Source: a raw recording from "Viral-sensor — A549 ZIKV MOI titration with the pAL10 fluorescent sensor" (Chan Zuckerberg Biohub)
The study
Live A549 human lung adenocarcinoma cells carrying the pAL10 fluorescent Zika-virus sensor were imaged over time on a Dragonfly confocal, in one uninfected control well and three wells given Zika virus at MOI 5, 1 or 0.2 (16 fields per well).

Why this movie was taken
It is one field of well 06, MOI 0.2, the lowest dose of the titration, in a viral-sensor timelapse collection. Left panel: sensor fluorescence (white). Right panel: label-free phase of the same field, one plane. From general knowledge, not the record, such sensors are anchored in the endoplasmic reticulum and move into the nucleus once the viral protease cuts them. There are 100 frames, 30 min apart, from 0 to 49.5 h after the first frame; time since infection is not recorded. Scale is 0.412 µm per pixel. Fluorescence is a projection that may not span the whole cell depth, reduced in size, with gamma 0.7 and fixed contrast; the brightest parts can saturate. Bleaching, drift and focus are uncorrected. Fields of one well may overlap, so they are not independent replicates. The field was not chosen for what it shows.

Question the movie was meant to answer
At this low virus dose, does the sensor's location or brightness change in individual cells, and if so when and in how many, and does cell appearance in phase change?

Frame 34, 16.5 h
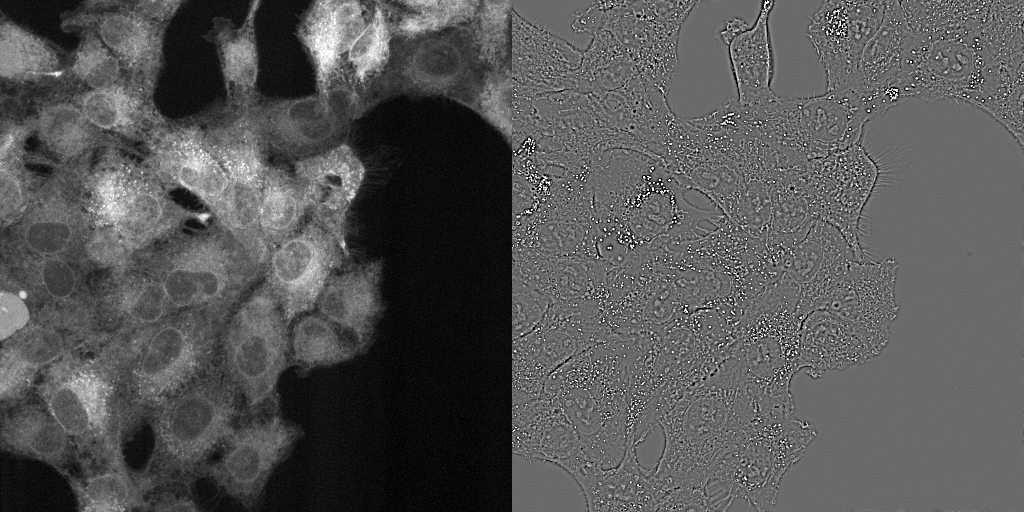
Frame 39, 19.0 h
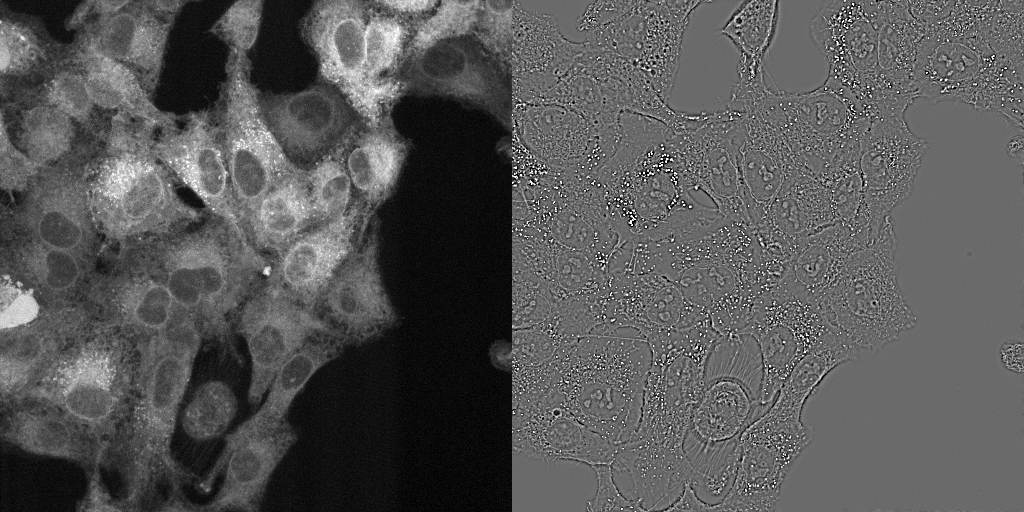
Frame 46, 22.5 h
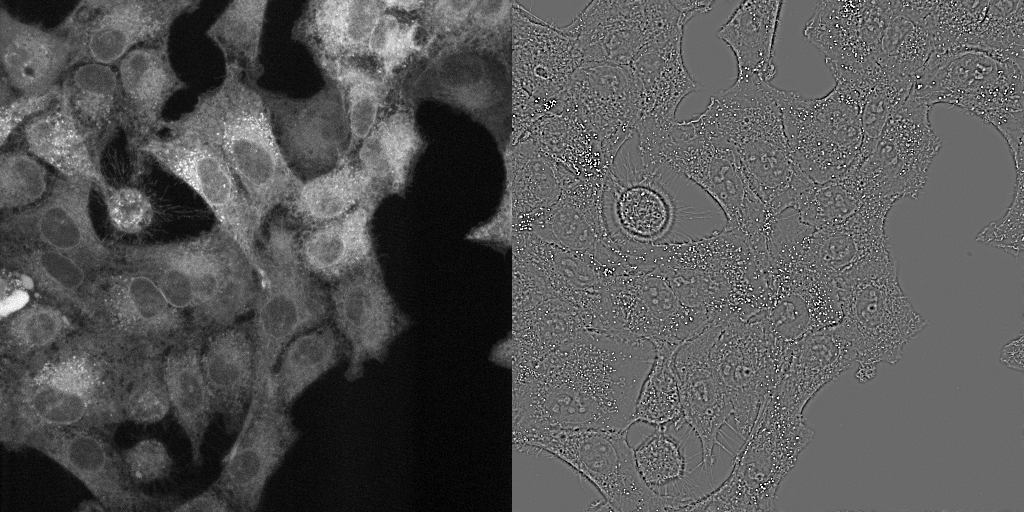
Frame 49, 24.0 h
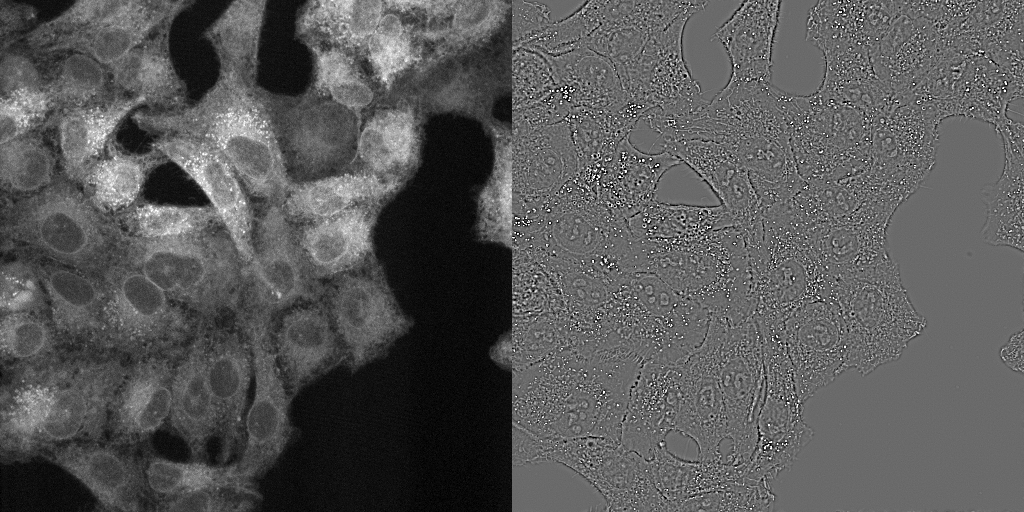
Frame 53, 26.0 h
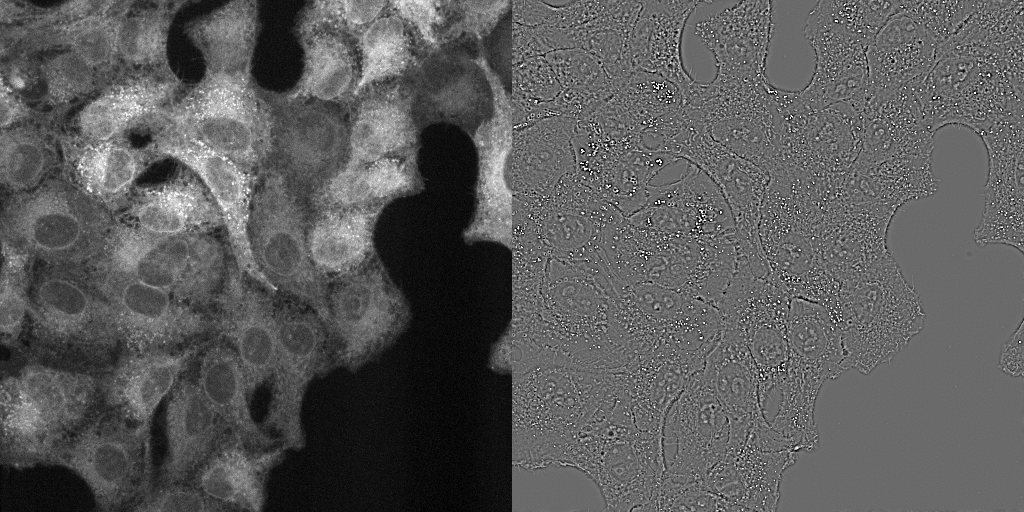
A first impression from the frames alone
Freed sensor leaves a vacuole-indented nucleus within one 30 min step. Sensor-free bodies with sharp phase rims press the filled nucleus into a crescent at 20-22 h. At 22.5 h the sensor is spread evenly through the cell with little change in total signal, and the cell later becomes rounded and granular. This order suggests mechanical or death-related rupture of the nuclear envelope before the plasma membrane fails, so the cleaved sensor may also report nuclear integrity. Mitotic envelope breakdown remains possible because the cell moves out of view.

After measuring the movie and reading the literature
Infected cell's sensor leaves nucleus, probably at division
A cell whose Zika sensor had already filled its nucleus suddenly spread that sensor through the whole cell, probably because it was dividing: it rounds up at once, and two cells seen whole in other fields do the same and split in two, but this cell's own division was not seen.

Missing tests first: there is no DNA or envelope marker, and the cell's second half is out of view, so division of the target was not seen.

The cell at the upper-left border does what the first reader described. Its nucleus fills with freed sensor over hours. At frames 41-45 a sensor-free body with a sharp phase rim dents it. Between frames 45 and 46 the sensor leaves the nucleus: core intensity halves (147 to 68). The local total is flat in a box (57.5 to 57.2) but falls 16% in a disc, both cut by the border. The projection may miss depth, but it would not make sensor appear throughout the cell.

The proposed mechanical or death-related rupture is not supported. The cell is already round at frame 47, slips along the border, and at frame 53 a small bright nucleus appears there, 22 then 60 um2. I infer re-import after division. Identity rests on position and shape. Against it, frame 52 looks dim before the nucleus is seen, the gap of 3.5 h is long, and the nucleus stays smaller than daughters elsewhere (36-60 against 87-126 um2).

Three other converted cells that spread their sensor in one step could be followed. Two of three rounded, divided and refilled two nuclei: one in 001002 at MOI 0.2 and one at MOI 5. Vacuoles preceded dispersal in the first but no large one in the second, so a vacuole is not required. The third, also at MOI 5, lost its sensor for a single frame (49) and regained it in the same lobed nucleus without rounding or dividing. Refilling alone therefore does not prove mitosis; the target resembles the two dividing cells because it rounds at once and does not refill by the next frame. A death in 001001 looks different, losing signal and leaving a blistered remnant.

I put mitosis at about 78%, death with a mistaken later nucleus at 10%, interphase rupture at 8%. The one-frame event is a lead in one cell: rupture, its cause and any link to Zika are untested, and its disc total fell 29%. The uninfected control opened had no converted nuclei and cannot test either.

The practical point is modest: a sudden fall in nuclear sensor can accompany division (two cells seen whole), so it should not by itself be scored as death or loss of infection.

The record has no paper. The nearest paper opened, a dengue protease reporter, did not describe this in the passages retrieved. Mitotic dispersal of a nuclear fluorescent protein is known (Ran-GFP, abstract), so this is a new case of a known kind.

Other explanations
(1) Vacuole-linked rupture of an interphase nucleus in the target, ~8%. For: the vacuole dents the nucleus just before, and a rupture-like event does occur in 1 MOI 5 cell. Against: immediate rounding, no return to the same nucleus in the next frames; 1 of 2 dividing reference cells dispersed without a large vacuole, so a vacuole is not needed. A notched nucleus in main keeps its sensor from frame 94 to 100, but the notch has no clear phase rim, so it is a weak counter-example. Cause was not tested.
(2) Death, with the later bright nucleus belonging to a different cell, ~10%. For: rounded granular cell, dim frame 52, identity rests on position at the border. Against: flecked sensor retained at frames 46-49. A death in 001001 (68->69) instead shows core 146->18, disc 65->44 and a blistered phase remnant.
(3) Failed or abnormal mitosis (slippage, one small nucleus), ~3%. For: long gap, only one small nucleus seen. Cannot be excluded, as the rest is out of view.
(4) Imaging artefact, <1% for the dispersal.

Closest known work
Nearest opened: PMC9640912 (keyword passages only), a DENV protease-cut fluorescent-protein-NLS reporter in live U2OS cells. Same: ER-tethered sensor accumulating in nuclei. Differs: dengue, U2OS, about 20-24 h; the passages returned for mitosis, division and vacuole terms did not describe dispersal at division, and its supplementary movies were not seen. Left as new: only the example that a converted Zika-infected A549 cell can disperse and re-import the sensor through division.
Not opened, abstracts only: PMC2755469, Ran-GFP nuclear in interphase and dispersed in mitosis, the same general behaviour without virus. PMC13761373, NLS-GFP time-lapse of nuclear blebs and rupture, no virus; the relevant comparison for interphase rupture. PMC5180086, Zika causes mitosis abnormalities in neural progenitors. PMC3814971, parvoviruses break the envelope by activating mitotic enzymes.

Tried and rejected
Automatic tracking of bright nuclei for one-step losses: many track ends were linking failures (core unchanged) or border exits and the MOI 5 list was truncated, so no rates are quoted. The second converted nucleus at the left border of main also loses its sensor at 48->49 and turns coarse and rounded in phase at 49-50, then is lost to view: mitosis and death cannot be separated, so it is counted for neither. One daughter in 001002 later loses its signal (core 237->70) with debris at frame 51, a probable death. The bright-blob count mixed cytoplasm with nuclei and was not used. Not run, and no calls remain: phase of the MOI 5 one-frame event, vacuole frequency in non-dividing converted cells and in uninfected mitoses; so no association between vacuoles and mitosis is claimed.
Data handling: the fluorescence is a projection that may not span the cell, so a rounded cell or re-formed nucleus may be only partly captured; that weakens all totals and the 0.4 ratio, but cannot by itself turn a filled nucleus into sensor spread through the cell. Gamma was inverted before measuring; the black point is unknown. Border cropping could produce the apparent disappearance and return, and the 30 min interval hides order within a step.

